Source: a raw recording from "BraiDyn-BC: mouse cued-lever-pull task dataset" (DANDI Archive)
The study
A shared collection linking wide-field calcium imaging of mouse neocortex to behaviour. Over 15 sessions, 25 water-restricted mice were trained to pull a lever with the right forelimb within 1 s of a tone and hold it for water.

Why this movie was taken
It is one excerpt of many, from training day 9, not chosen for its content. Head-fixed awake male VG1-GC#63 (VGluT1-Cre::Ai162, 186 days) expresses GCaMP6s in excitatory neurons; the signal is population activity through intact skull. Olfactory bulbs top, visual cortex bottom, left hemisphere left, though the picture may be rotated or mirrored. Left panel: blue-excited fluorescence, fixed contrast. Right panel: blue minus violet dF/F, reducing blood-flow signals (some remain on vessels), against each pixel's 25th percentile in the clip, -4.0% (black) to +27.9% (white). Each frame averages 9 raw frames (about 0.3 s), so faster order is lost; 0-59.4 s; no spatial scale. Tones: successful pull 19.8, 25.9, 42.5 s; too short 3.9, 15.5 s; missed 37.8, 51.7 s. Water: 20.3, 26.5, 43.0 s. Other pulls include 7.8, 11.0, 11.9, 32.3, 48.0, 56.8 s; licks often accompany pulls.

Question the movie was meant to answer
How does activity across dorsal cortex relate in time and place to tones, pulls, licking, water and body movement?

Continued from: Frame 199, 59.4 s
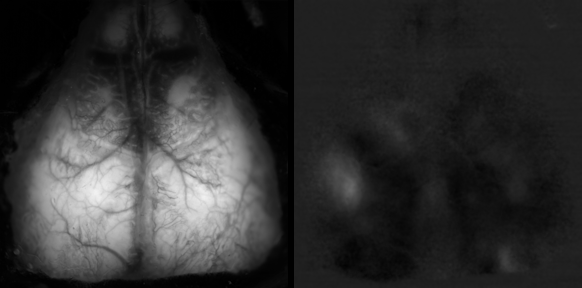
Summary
Excitatory neurons across the mouse's dorsal cortex work as a bilateral network that switches between quiet and brief bursts. Frontal motor, lateral and central-parietal somatosensory cortex repeatedly become active together (0.0 s, then around trials and pulls), sometimes with visual cortex. Bursts usually fade frontally first, while parietal or posterior areas persist (12-14, 16-18, 53.7-54.6 s). Limb feedback, whisking and posture probably shape this order, with GCaMP6s smoothing it.

The three rewarded trials start bursts by 20.1, 26.1 and 42.9 s. The first two stay active for over 3 s and share a parietal, frontal, then posterolateral sequence, whose later steps come around lever release; the third ends sooner. Pulls without a tone also accompany bursts (8.1, 11.4-12.9, 32.4-33.6, 57.0 s).

Other states break this pattern. Frontal and lateral cortex activate without limb cortex (9.9, 55.8 s), visual cortex is active while limb cortex is quiet (31.8 s), retrosplenial cortex rises as lateral areas sink (45.9 s), and a lateral patch activates with a medial strip in the left-hand hemisphere only (51.3-51.9, 59.4 s). Baseline is each pixel's 25th percentile, so shallow dips below it are expected; the deepest may include residual blood signal.

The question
Largely in time, only partly in cause. Activity follows movement closely: in 2 s bins, frontal and central-parietal signals correlate with the load sensor at about 0.9, and visual cortex at about 0.5. Every large frontal burst includes a recorded pull or lick, with or without a tone; the events without either (9.9, 41.1, 55.8 s) are small. A tone is neither necessary nor sufficient: after the missed tone at 51.7 s cortex stays quiet until a late pull (52.8 s), whereas the burst at the 37.8 s tone comes with a lick. Two rewarded bursts begin largely before water (20.1, 26.1 s), so reward cannot start them; the third (42.9 s) is not resolved from water, but movement had begun. Parietal activity outlasts licking at 22-23.4 s, so limb load or posture probably sustains it as much as drinking. Averaging over 0.3 s, slow GCaMP6s and few trials prevent separating tone, pull and feedback, and whisking and eye movement are not recorded here.

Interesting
1. Visual cortex is active while limb cortex is suppressed at 31.8, 37.2 and 51.0 s, on either side. This could be visual input, eye movement or a spontaneous state that competes with limb processing. I am fairly sure of the pattern, but unsure of its cause. Pupil and eye video, and recording in darkness, would test it.

2. Retrosplenial cortex usually rises and falls with the sensorimotor bursts at a lower level, but stands out weakly as lateral cortex quiets (10.2-10.8, 45.9 s), though not at 54.6 s. It could mark disengagement between movements. Confidence is low to moderate, because residual blood signal could contribute. Averaging over many movement offsets, with a GFP control mouse, would test it.

3. The olfactory bulbs follow frontal cortex by about 0.9 s on average, and by 0.6-0.9 s in two other sessions from this animal, and they stay raised as it quiets (18.3, 45.9 s). Sniff-driven mitral or tufted cell activity, or cortical feedback axons, could explain this. They fall over about a second, slowly enough for GCaMP6s. Confidence in the lag is high, in its cause low to moderate, since a slow blood signal could also lag. Nasal airflow recording and a GFP control would separate these.

